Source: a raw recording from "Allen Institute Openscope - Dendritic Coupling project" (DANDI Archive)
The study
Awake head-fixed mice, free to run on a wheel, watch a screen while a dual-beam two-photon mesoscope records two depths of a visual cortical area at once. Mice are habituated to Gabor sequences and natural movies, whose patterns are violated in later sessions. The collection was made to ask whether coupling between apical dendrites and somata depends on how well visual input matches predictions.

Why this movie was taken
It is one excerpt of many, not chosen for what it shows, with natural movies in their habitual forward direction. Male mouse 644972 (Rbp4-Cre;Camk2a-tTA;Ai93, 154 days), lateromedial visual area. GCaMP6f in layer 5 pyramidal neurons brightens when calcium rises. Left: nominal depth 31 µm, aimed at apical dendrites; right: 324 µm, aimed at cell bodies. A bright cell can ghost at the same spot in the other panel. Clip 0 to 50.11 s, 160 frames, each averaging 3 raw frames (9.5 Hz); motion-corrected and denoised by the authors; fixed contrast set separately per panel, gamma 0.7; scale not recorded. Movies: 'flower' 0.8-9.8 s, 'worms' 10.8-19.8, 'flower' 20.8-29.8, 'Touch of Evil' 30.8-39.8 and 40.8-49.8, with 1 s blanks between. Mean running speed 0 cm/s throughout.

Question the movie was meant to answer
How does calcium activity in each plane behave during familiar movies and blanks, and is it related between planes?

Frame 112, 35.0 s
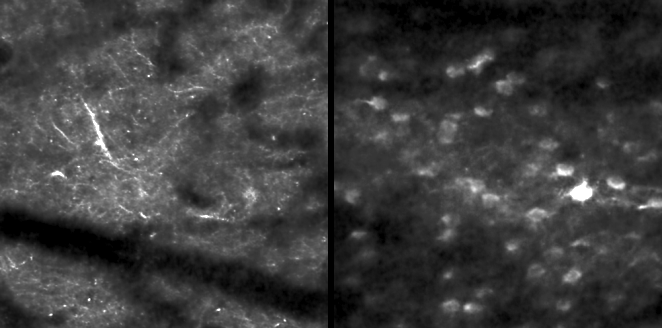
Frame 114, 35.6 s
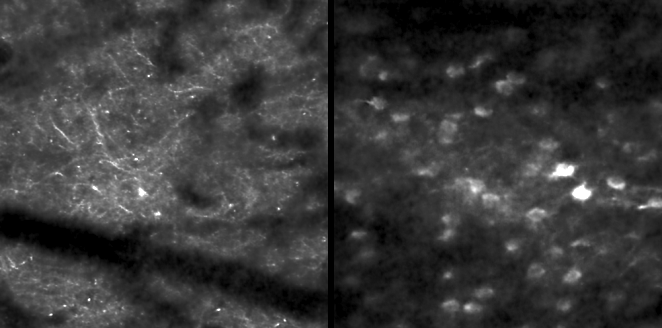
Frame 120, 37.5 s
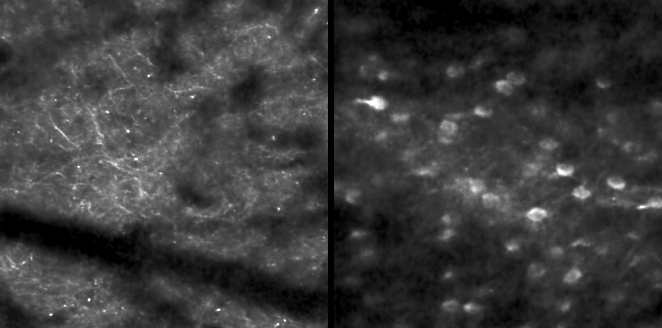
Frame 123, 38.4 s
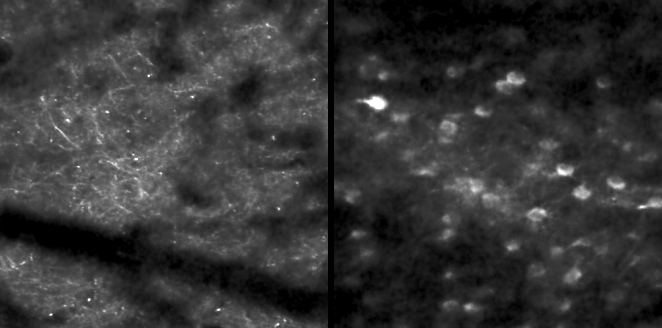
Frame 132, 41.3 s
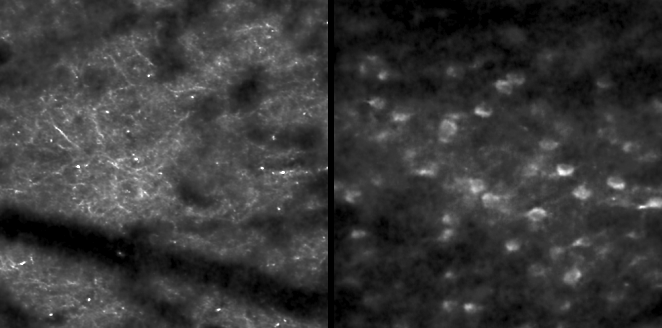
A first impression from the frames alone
Paired tuft flares may be displaced from their somata in a shared direction, as an oblique apical axis would predict. Seen: around 34.7, 35.6, 45.7 and 47.9 s, many superficial segments that flare with a deep soma lie to the same side of it. Inference: lateral visual cortex is curved, so a vertical imaging beam may cut apical trunks obliquely, and distance alone would then be a poor reason to reject ownership. Tapering processes running within the deep plane are compatible with tilt. Against this, the lower-soma pairing at 13.9 s and the far-margin pairing do not fit one shift, and the superficial mesh is densest on that side, so flares are more likely there by chance.

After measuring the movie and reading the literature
Surface flares lean left of co-active deep cells
At four moments in one mouse, 20 of 22 surface flares lay to the left of the deep cell firing with them, but about 18 would be expected from where the cells sit in the picture, and only one of the four pairings clearly came back on another day.

Layer 5 pyramidal neurons send a trunk up to a tuft near the surface. If trunks lean relative to the beam, tufts should appear shifted from their somata in one direction. The first reader suspected this from four moments.

Tests that are missing or came out against it come first. Trunk tilt could not be measured, as there is no structural stack. The strictest test of one shared vector, shifting one plane in time so that neighbours keep co-firing, is negative (p 0.12). No single movie is significant (0 of 6).

The pattern itself is seen. At frames 111, 114, 145 and 153, 20 of 22 superficial flares lie left of the named soma. But these somata sit right of centre, and from the position of all 115 superficial events in this movie about 18 of 22 would lie left anyway (list). The four moments alone show little beyond geometry.

Pooling three days of the same field gives more. Superficial responses cluster at (-116,+24) px from the soma, with signal in 14 of 37 eligible cells against 4 of 41 at the mirror position. Shuffling somata among maps keeps both densities, and the cluster survives (p 0.0025; 0.005 without edge cells). The time shift leaves a left-right contrast (p 0.02, the floor of that test; 0.06 without the giant and right-central cells). Repeated cross-day sites lean left, but only at p 0.09 against shuffling, and scatter widely. Two other mice show no significant left offset.

Are the pairs real? One of the four named pairings clearly recurs: the far-upper soma with its three-armed figure, next day, footprint correlation 0.68. A second recurs weakly; two do not recur specifically. A giant edge cell fires with branches meeting about 120 px to its left and returns a day later. Overall, recurring footprints bring a recurring deep pattern in 11 of 63 cases, against about 8 by chance, and 7 of 23 against about 3 for the stronger matches. So a few pairs are credible and distance alone is a poor reason to reject them, but most assignments are unproven.

Cropping, short excerpts, three-frame averaging and co-firing neighbours could together produce an apparent shared vector; a sideways optical offset is not excluded in this movie. They would hardly make a branched figure recur.

A slant shared by apical dendrites is known in mouse visual cortex, mainly from layer 5b downward (PMC9900837), and tuft-soma coupling is established (PMC6974354). What is left is a tentative left bias in one LM field of one mouse. The full recordings and a structural stack would decide.

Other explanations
1. Density and edge geometry (0.45, leading). For: 20 of 22 against 18.4 expected (a check list); cross-day left excess within 200 px (35 left, 16 right) gives p 0.09 against cell shuffling; two of the three best pairs have somata at x about 308-317, which can hardly pair rightward. Against: soma shuffling keeps both densities and gives p 0.0025, 0.005 without edge cells.

2. Wide tufts sampled few times, no common tilt (0.3). For: cross-day displacement scatter is large (SD 68 px across, 88 px along the vertical); other mice show none. Against: left-right contrast under time shift p 0.02, at its floor.

3. Co-firing neighbours share one tuft and are counted as several (contributes, 0.4). For: (229,170) and (246,192) fire close together at f111-114 here and f31-34 on day 156; time shift, which keeps this, removes the single peak. The returning three-armed figure also coincides with (247,192), though that soma's f111 event did not light it.

4. Optical sideways offset of the two planes (0.1). Shading matches near zero in the two later same-mouse movies ((-16,-8), r 0.58; (0,0), r 0.80) but is ambiguous here: best at (-120,-56), r 0.53, against 0.47 at zero. Not excluded for this movie.

5. Processing. Three-frame averaging and denoising blur timing to about 0.3 s and raise chance coincidences; per-plane motion correction could add a small offset; cropping forces edge somata to pair inward; 50 s excerpts give few events per cell. These could produce the apparent shared vector. They are unlikely to make a branched footprint recur on another day.

6. Crosstalk sits at zero offset and was masked.

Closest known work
Nearest: PMC9900837 (opened, passages), electron microscopy column in mouse visual cortex. Deep neurons' apical dendrites leave the direct pia-to-white-matter line, a slant shared across cell classes and argued to be biological. Same: shared slant of pyramidal axes. Different: anatomy, VISp portion, slant from layer 5b downward with little above; here the question concerns 31-324 um nominal depth in LM, from activity. Left as new: only a tentative left bias of co-active superficial flares in one field.

PMC6974354 (opened, keyword passages; abstract): V1 layer 5 tuft-wide events highly coupled to soma and trunk. Same: tuft and soma co-fire, so recurring pairs are expected. Different: no shared lateral offset in the passages read; full text not read.

PMC10192216 (opened, passages): earlier project, separate mice per plane; no pairing.

PMC10860604 (not opened; abstract): somata and dendrites over days; no pairing in the abstract.

PMC11981939 (not opened; abstract): MICrONS volume including LM, where slant could be measured.

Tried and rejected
- Pixel cross-correlogram: finds zero-offset crosstalk strongly in the other five movies (z 9.5-57) and less here (4.8), so it works; its main-movie peak at (-146,-52) appears to be mostly one cell. Not used for a shared vector.
- Soma-flare position correlation over event pairs: 0.11 in x and 0.21 in y in this movie, near zero or slightly negative in x elsewhere. Does not support a fixed shift, but diluted by chance pairs.
- Soma-centred asymmetry of the deep plane: no direction in this field (p 0.43-0.85). No positive control, so a weak negative.
- Jackknifes without the giant: pooled 0.0125; with two or more events per cell p 0.022 but peak at (-196,32); main+day 156 p 0.10; days 155+156 p 0.07; main+day 155 p 0.02.
- Cross-day sites: 61 against 19 by time shift; rightward sites also exceed chance (16 against 6.7, p 0.02); 15 of 20 cells average left.
- Partner failures: (246,192) flared on day 155 without its sites; upper flare followed 2 of 4 far-upper events; (41,102) to (315,14) 2 of 6 events, never on day 156.
- 13.9 s counterexample: the superficial figure recurs on day 156 (0.58), but four somata brighten both times, one of which, (147,112), would give (-72,-69). Ambiguous, neither for nor against.
- Not run: split-half test of the vector on held-out cells; cross-day pairing in mouse 621603 (deep planes register at 0.85, superficial only 0.48).

